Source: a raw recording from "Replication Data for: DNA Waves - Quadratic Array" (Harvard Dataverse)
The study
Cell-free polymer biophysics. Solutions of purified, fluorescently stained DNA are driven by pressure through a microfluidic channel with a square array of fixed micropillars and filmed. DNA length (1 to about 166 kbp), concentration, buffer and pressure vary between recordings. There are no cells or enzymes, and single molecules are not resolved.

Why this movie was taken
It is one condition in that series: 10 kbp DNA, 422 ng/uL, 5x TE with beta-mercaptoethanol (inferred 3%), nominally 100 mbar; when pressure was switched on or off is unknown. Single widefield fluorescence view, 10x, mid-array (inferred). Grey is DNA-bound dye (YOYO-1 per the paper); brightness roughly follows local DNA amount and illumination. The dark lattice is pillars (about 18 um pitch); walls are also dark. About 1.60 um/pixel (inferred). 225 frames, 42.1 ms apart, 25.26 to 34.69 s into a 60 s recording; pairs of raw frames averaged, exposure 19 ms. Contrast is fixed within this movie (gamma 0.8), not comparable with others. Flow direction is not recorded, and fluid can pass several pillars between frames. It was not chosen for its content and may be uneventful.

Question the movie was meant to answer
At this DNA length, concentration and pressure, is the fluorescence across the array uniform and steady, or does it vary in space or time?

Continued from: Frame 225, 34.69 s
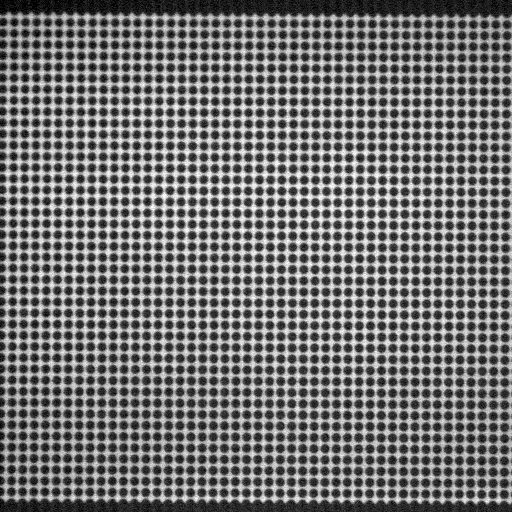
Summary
The system is a semi-dilute solution of dye-stained 10 kbp DNA driven between the pillars of an array. At 422 ng/µL it is about three times its overlap concentration [PMC9611613], yet at most weakly entangled. The fluid is flowing: between 29.3 and 31.0 s and between 32.7 and 33.5 s, five faint bright bodies, probably aggregates or stained particles, are carried the same way along their lanes at 0.87 to 0.99 mm/s, about two pillars per frame and 20 ms from pillar to pillar. Pillars should therefore repeatedly shear and stretch the coils, and stress outlasting the trip between pillars could make the flow unstable and sort DNA into richer and poorer regions.

No such sorting was visible. From 25.26 to 34.69 s the DNA filled the array evenly between both side walls, and no dense or depleted patch spanning several pillars formed, travelled or lingered, over longer intervals (26.19 to 27.36 s, 28.54 to 30.90 s) or in single 42 ms steps (26.19, 33.85 and 33.89 s). Short chains probably store too little elastic stress at this speed, but that was not tested, because stretch is not visible.

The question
The fluorescence is uniform across the array and steady in time, apart from smooth dimming of about a third toward the field corners that is probably illumination, the few small bodies passing through, and a slow drift of about 1% in lanes along the channel. A travelling wave of about 1% spanning ten pillars should have been detectable, and none was. The movie answers the question well for patches several pillars wide during these 9.4 s in flowing fluid; the actual pressure at the chip is not recorded. Weaker, sub-gap, very fast or depth-cancelling variations, and other parts of the recording, remain untested.

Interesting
First, rare faint bodies reveal the flow, and the same solution at a nominal 200 mbar carries similar bodies at about 2.0 mm/s, roughly twice as fast. I am sure of the motion, unsure what the bodies are. Filtering the sample, or adding tracer beads, would settle that and map the flow.

Second, the gaps along and across the flow carry the same DNA signal to about 1%, without wakes behind pillars, and no bright rims or blocked gaps build up. Flow here probably leaves little concentration imprint and DNA adheres little, although a thin layer would be unresolved. Imaging at high magnification, with polarization to report stretch, would test both.

Third, the overall signal falls by less than half a per cent over 9.4 s while individual lanes drift by about 1%. Replacement of exposed DNA roughly every 0.9 s probably hides bleaching, and the lanes probably carry slightly uneven incoming DNA. I am fairly sure of the drift, less sure of its origin. Comparing decay at zero and known pressure, and imaging the inlet, would separate these.

